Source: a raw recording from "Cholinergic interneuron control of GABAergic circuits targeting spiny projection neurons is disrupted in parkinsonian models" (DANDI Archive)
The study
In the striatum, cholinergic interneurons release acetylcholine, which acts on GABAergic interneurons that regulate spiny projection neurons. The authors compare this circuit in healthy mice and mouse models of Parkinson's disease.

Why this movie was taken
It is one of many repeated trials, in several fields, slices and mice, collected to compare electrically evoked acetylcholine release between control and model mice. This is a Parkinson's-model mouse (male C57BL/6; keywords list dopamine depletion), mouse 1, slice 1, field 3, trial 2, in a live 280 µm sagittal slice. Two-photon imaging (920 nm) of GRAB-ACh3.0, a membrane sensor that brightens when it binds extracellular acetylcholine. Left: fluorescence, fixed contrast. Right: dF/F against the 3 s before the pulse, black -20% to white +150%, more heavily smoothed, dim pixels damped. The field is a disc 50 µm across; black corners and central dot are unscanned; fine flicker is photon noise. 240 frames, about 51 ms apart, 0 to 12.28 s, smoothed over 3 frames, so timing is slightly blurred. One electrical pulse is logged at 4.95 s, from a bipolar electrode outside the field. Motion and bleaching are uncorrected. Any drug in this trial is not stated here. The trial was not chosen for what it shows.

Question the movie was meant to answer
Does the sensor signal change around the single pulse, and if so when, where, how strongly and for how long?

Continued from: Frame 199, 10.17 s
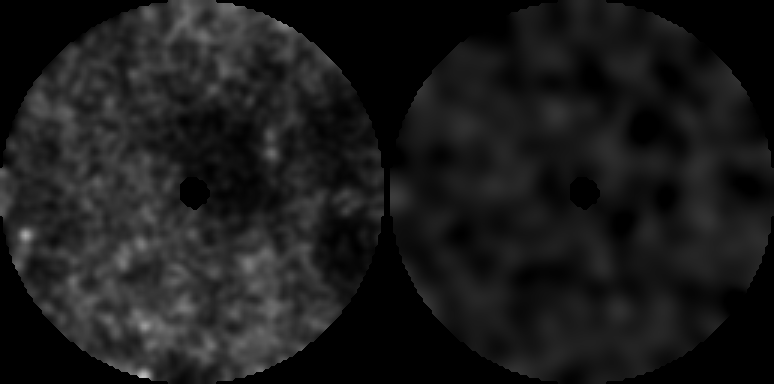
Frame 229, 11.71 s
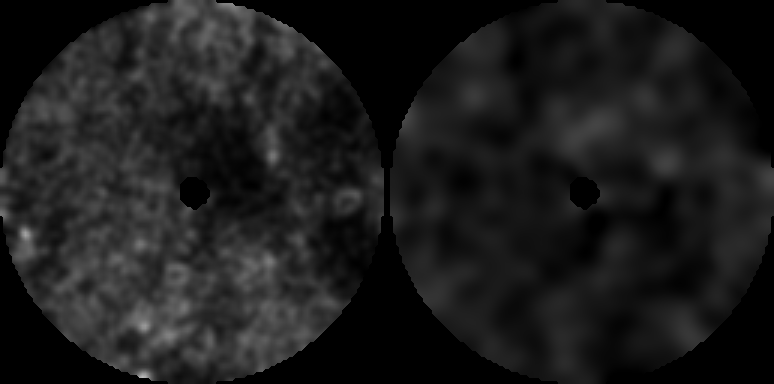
The neuropil shows no release event from about 5.1 to 6.7 s after the peak, and its acetylcholine signal stays close to rest. GRAB-ACh3.0 dF/F averages about 4% below baseline. Faint patches near the central sensor-poor area at 11.46 and 11.71 s change place and stay within the earlier flicker, so they are not evidence of local release. The slow dimming continues by only about another percentage point. A decline this gradual, already under way before the pulse, fits bleaching much better than the start of a cholinergic pause.

The ring-shaped process and the sensor-rich streak beside the central dim area keep their positions, so the flat signal is unlikely to come from the tissue moving out of view. The cholinergic axons therefore gave one resolvable, nearly field-wide release, with the sensor signal peaking about 0.1 s after the pulse at roughly 100-120%, halving about a quarter of a second later and falling to about a twentieth of its peak within 1 s. Whether dopamine loss shaped its size or duration needs comparison with control mice.

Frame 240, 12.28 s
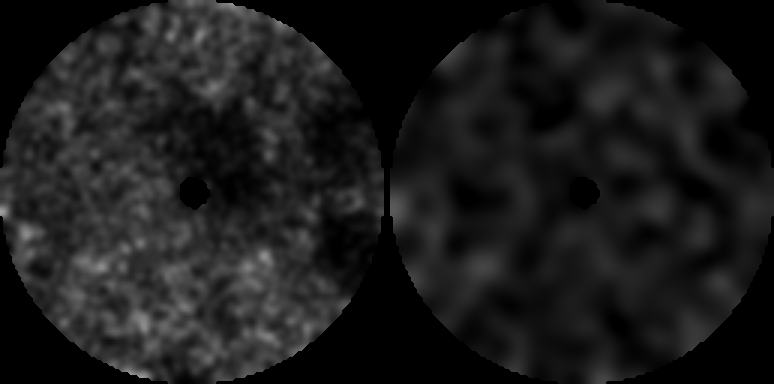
The neuropil shows no release event to the end of the recording, about 7.2 s after the peak. GRAB-ACh3.0 dF/F averages about 5% below baseline, the end of a slow slide that began before the pulse and probably reflects bleaching, and its faint patches rearrange between moments without growing or spreading. The cholinergic axons therefore show no late, field-wide release and no sudden shared dip that would suggest a pause, although scattered small events or a weak change in tone could still be hidden in the noise and drift.

At 12.28 s the mottling becomes more contrasted, with lighter and darker spots mixed across the field, while the ring-shaped process and the streak beside the central sensor-poor area lose definition. Both were still recognisable at 12.18 s, so a noisier final frame, perhaps with fewer neighbours to average or a slight shift, explains this better than many sites releasing acetylcholine at once.

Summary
Striatal cholinergic interneurons branch so densely that a 50 µm field probably contains many release sites. Acetylcholinesterase and diffusion clear the transmitter, and acetylcholine excites GABAergic interneurons that inhibit spiny projection neurons. For nearly 5 s the neuropil rested, with no resolvable release event. Around the pulse at 4.95 s, acetylcholine rose through most of the sensor-rich tissue. GRAB-ACh3.0 dF/F climbed from its first rise at 4.88 s, a lead that frame smoothing could produce, to roughly 100-120% near 5.04 s. The axons were probably recruited together, since no front crossed from one side and the rim's lag fits scan order. The signal fell to about three-fifths of its peak by 5.24 s, half by about 5.3 s, a third by 5.39 s and a quarter by 5.50 s, close to an exponential with a 0.3 s time constant. It was near 6% at 5.96 s and zero by about 6.8 s. Clearance and sensor unbinding probably both shape this decay; in other slices, inhibiting acetylcholinesterase lengthened the same sensor's signal (PMC13449880). No second field-wide release followed until 12.28 s, while the signal sagged slowly to about 5% below baseline.

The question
The movie answers this clearly for this trial. GRAB-ACh3.0 signal rises around the pulse across nearly all sensor-rich neuropil (4.88-4.98 s), peaks near 5.04 s at about 100-120%, is halved a little over a quarter of a second later, and is mostly over within 1 s, with a faint tail to about 6.8 s. Sensor-poor areas beside the centre and on the flank look weak mainly because they hold little sensor and are damped; their raw fluorescence rises by roughly 70-80% of its own low baseline. Frames from 0 to 4.62 s and 7.09 to 12.28 s show no comparable event. The answer is partial for exact latency, individual release sites and absolute acetylcholine level. The effect of the Parkinson's model cannot be judged from one trial: two control trials peaked near 75%, but another slice of this same mouse reached only about 50%. Any drug present is unknown.

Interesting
1. The neuropil shows no resolved dip after the surge (5.96-12.28 s). The late sag of about 5% began before the pulse and appears in control trials too, so it is probably bleaching. Cholinergic cells may not pause here, perhaps because dopamine is lost, but low tone, drift or noise could hide a pause. Confidence is low. Bleach-corrected averaged trials, cell-attached recordings and D2 drugs in control and model slices would test this.

2. Apart from the scan lag, acetylcholine signal rises and falls almost uniformly, halving in about 0.2-0.3 s in every sensor-rich sector, without a lasting hot spot; the bright patch beside the centre at 5.24 s collapsed by 5.29 s. This suggests densely overlapping release or rapid mixing. Confidence is moderate, as smoothing blurs small sites. Faster line scans, repeated-trial maps and labelled cholinergic axons could separate these possibilities.

3. A ring about 3 µm across keeps its place between sensor-poor areas, and tissue around it reaches perhaps 60% near the peak. It may be sensor-bearing membrane of a dendrite or other process exposed to acetylcholine. Confidence is moderate that it is structure, low for its identity. A z-stack with a cell fill or vessel dye would help.

